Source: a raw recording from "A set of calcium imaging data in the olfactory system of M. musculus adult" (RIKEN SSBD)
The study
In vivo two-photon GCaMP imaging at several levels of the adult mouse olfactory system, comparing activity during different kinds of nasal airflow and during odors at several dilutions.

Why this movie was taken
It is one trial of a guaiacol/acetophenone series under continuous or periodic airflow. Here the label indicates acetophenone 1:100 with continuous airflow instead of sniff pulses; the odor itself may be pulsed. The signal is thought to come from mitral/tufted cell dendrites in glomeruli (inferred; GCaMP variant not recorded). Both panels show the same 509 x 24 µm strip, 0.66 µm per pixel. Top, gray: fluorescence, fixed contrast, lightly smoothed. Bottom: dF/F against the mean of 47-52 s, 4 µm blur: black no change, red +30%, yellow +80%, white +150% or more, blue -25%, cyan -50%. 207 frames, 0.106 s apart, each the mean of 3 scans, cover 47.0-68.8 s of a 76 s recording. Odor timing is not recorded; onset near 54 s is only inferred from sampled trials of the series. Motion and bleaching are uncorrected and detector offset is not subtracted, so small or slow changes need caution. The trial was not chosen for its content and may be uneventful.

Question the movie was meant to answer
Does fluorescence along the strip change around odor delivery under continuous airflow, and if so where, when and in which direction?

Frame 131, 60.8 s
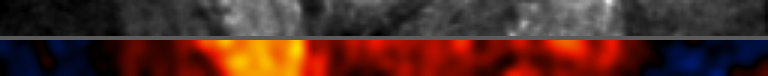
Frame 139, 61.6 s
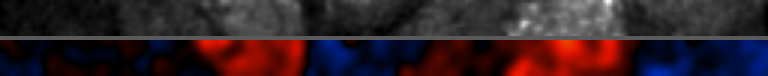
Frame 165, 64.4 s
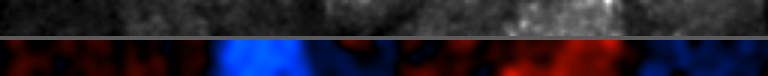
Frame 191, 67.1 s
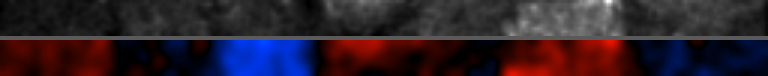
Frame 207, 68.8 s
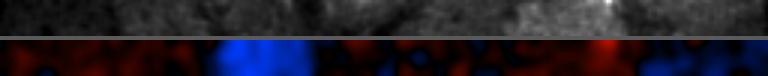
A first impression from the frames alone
Glomerulus-filling suppression lasting about 7 s follows the strongest excitation. Seen: this glomerulus exceeds 150% during the volleys, then sinks to about 25% below baseline and is still about 20% below at the end. The dip fills it to sharp edges while the adjacent partner stays near baseline, so bleaching or sideways movement alone is a poor explanation. The unsubtracted detector offset means the true fractional drop is probably larger. Inference: ongoing tuft activity is switched off after strong drive, through silenced sensory axons, presynaptic GABA-B inhibition or slow tuft hyperpolarization. The duration is long for fast synaptic inhibition.

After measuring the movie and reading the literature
After an odor, a glomerulus goes quiet
After about six seconds of odor, one strongly responding relay station in a mouse's olfactory bulb stayed below its resting brightness until filming ended 5.7 to 7.9 seconds later, in all five trials of what appears to be one animal, and in both trials with pulsed air it followed the pulses much less than before.

Not testable here: there is no blank trial, no structural channel against axial motion and no recording of sensory input. The cause is therefore inferred throughout.

Olfactory glomeruli are partly active between odors, driven in part by airflow and spontaneous firing of sensory neurons (PMC13116878). The question is whether one strongly responding glomerulus, S, sinks below rest after odor. It does in 5 of 5 movies: color dF/F -0.20 to -0.35, against -0.04 to +0.04 in pre-odor sham windows. It stays down to the end of every film, 5.7-7.9 s, so the reported 7 s is a lower bound. The dip fills the excited territory. Lateral shift is below 0.2 native pixel in all five. Averaging of 3 scans, blur and display scaling alter its depth, not its existence.

Two of the five movies have periodic airflow, and in both S follows the 0.6 s air pulses before odor and much less afterward: amplitude falls by 92% after acetophenone and 78% after guaiacol, still above the noise floor, with partial return. The air has not stopped, because W, N and A keep their pulses in both. B acts as its own control, once per odor: acetophenone does not excite it and it neither dips nor loses its pulses; guaiacol excites it, and under periodic air it dips by 0.15 and loses about 40%. Bleaching or movement would not choose by odor.

Several results limit this reading. L and R also lose pulses in both trials, so S is not unique. L does so once with its level raised, so level and pulses can separate. R does so without sustained mean excitation. W with acetophenone and B with guaiacol in continuous air are strongly excited and show no clear dip, so strong drive alone does not predict it. Relative to brightness, S's pulses shrink less after guaiacol, and nonlinear GCaMP could account for part of that.

The first reader's observation is thus confirmed, and that ongoing activity is reduced is well supported; the causes offered are untested. I favor adaptation of sensory neurons or presynaptic inhibition, since suppressed M/T calcium usually comes with suppressed glutamate (PMC8059884) and long odor reduces peripheral input for minutes (PMC4585128). Dendritic hyperpolarization and lateral inhibition remain open.

The probable source, Iwata et al. 2017, could not be read and may plot these trials. Nearest among papers opened is PMC8059884; what may be new is only the seconds-long, glomerulus-dependent weakening of air-pulse following after odor. It rests on two trials of one strip, apparently one animal. I score it as a new case of a known kind.

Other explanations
1. Slow hyperpolarization or local inhibition of mitral/tufted dendrites with sensory input intact: about 30%, not testable from dendritic calcium alone. Against: long for fast inhibition (established knowledge); suppressed M/T calcium nearly always came with suppressed glutamate in PMC8059884. 
2. Lateral or centrifugal inhibition: about 20% as contributor. For: R dips (-0.152, -0.172) and loses pulses in 2 of 2 periodic trials although its mean odor change is only -0.012 and +0.042. Against for S: W, N and A in the same strip keep their pulses. 
3. Response strength alone: rejected by two counterexamples, W with acetophenone (peak +4.3) and B with guaiacol in continuous air (peak +3.8, color -0.010). These are peaks relative to display F0. 
4. Bleaching, lateral motion, clipping, projection: <3%. Region-specific, odor-dependent in B, reversible across trials, <0.2 native px. Axial motion is not excluded by measurement. 
5. Airflow stopped or weakened after odor: as a global cause rejected by W, N, A; regional change <5%. 
6. Nonlinear GCaMP: may shrink pulses at low calcium, cannot create the dip itself; plausible for part of the guaiacol result. 
7. Baseline raised by ambient odor before the trial: about 10%; alters the meaning of the dip.

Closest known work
Nearest opened: PMC8059884 (passages): paired glutamate and calcium in M/T glomeruli; suppressed calcium usually comes with glutamate below baseline, attributed among others to sensory adaptation. Same: M/T glomerular signal below baseline. Differs: its window ends 0.5 s after odor offset and the passages do not test air pulses afterward. PMC4585128 (passages): 30 s of odor weakens later odor responses in M/T GCaMP2 glomeruli for minutes, through reduced peripheral input; tests odor, not resting level or airflow. PMC13116878 (passages): glomerular resting calcium is partly driven by airflow and sensory spiking; explains why there is a baseline to lose, no loss after odor in the passages. Others opened in passages, no matching after-suppression found there: PMC6597857, PMC7335155 (28), PMC3610170 (24), PMC4219419 (25), PMC6175855 (29), PMC11521970 (30), PMC11908152 (31). Iwata 2017 not opened. Left as possibly new: only the seconds-long reduction of air-pulse following after odor in some glomeruli of a strip and not others, 2 trials.

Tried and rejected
Gray-panel depth (-0.51) as absolute value: rejected, display black level lowers F0; replaced by color panel decoded from the palette. My first draft said S nearly stops and is selective: narrowed, since L, R and (guaiacol) B lose pulses too and S stays above the noise floor. 'Follows strong excitation' as a rule: counterexamples W and B. 0.6 s amplitude in continuous-airflow trials: not informative, no pulse before odor. L in level comparisons: dim, and its level rises after odor in 4 of 5 movies. Two final searches were refused for lack of quota. Number of animals and order of trials are unknown. The movie averages 3 scans, blurs by 4 um and excerpts 47-68.8 s: averaging slightly weakens 0.6 s pulses equally before and after; blur softens edges but cannot make a dip about 60 um wide; the excerpt hides recovery. None could create the dip or its odor dependence in B.

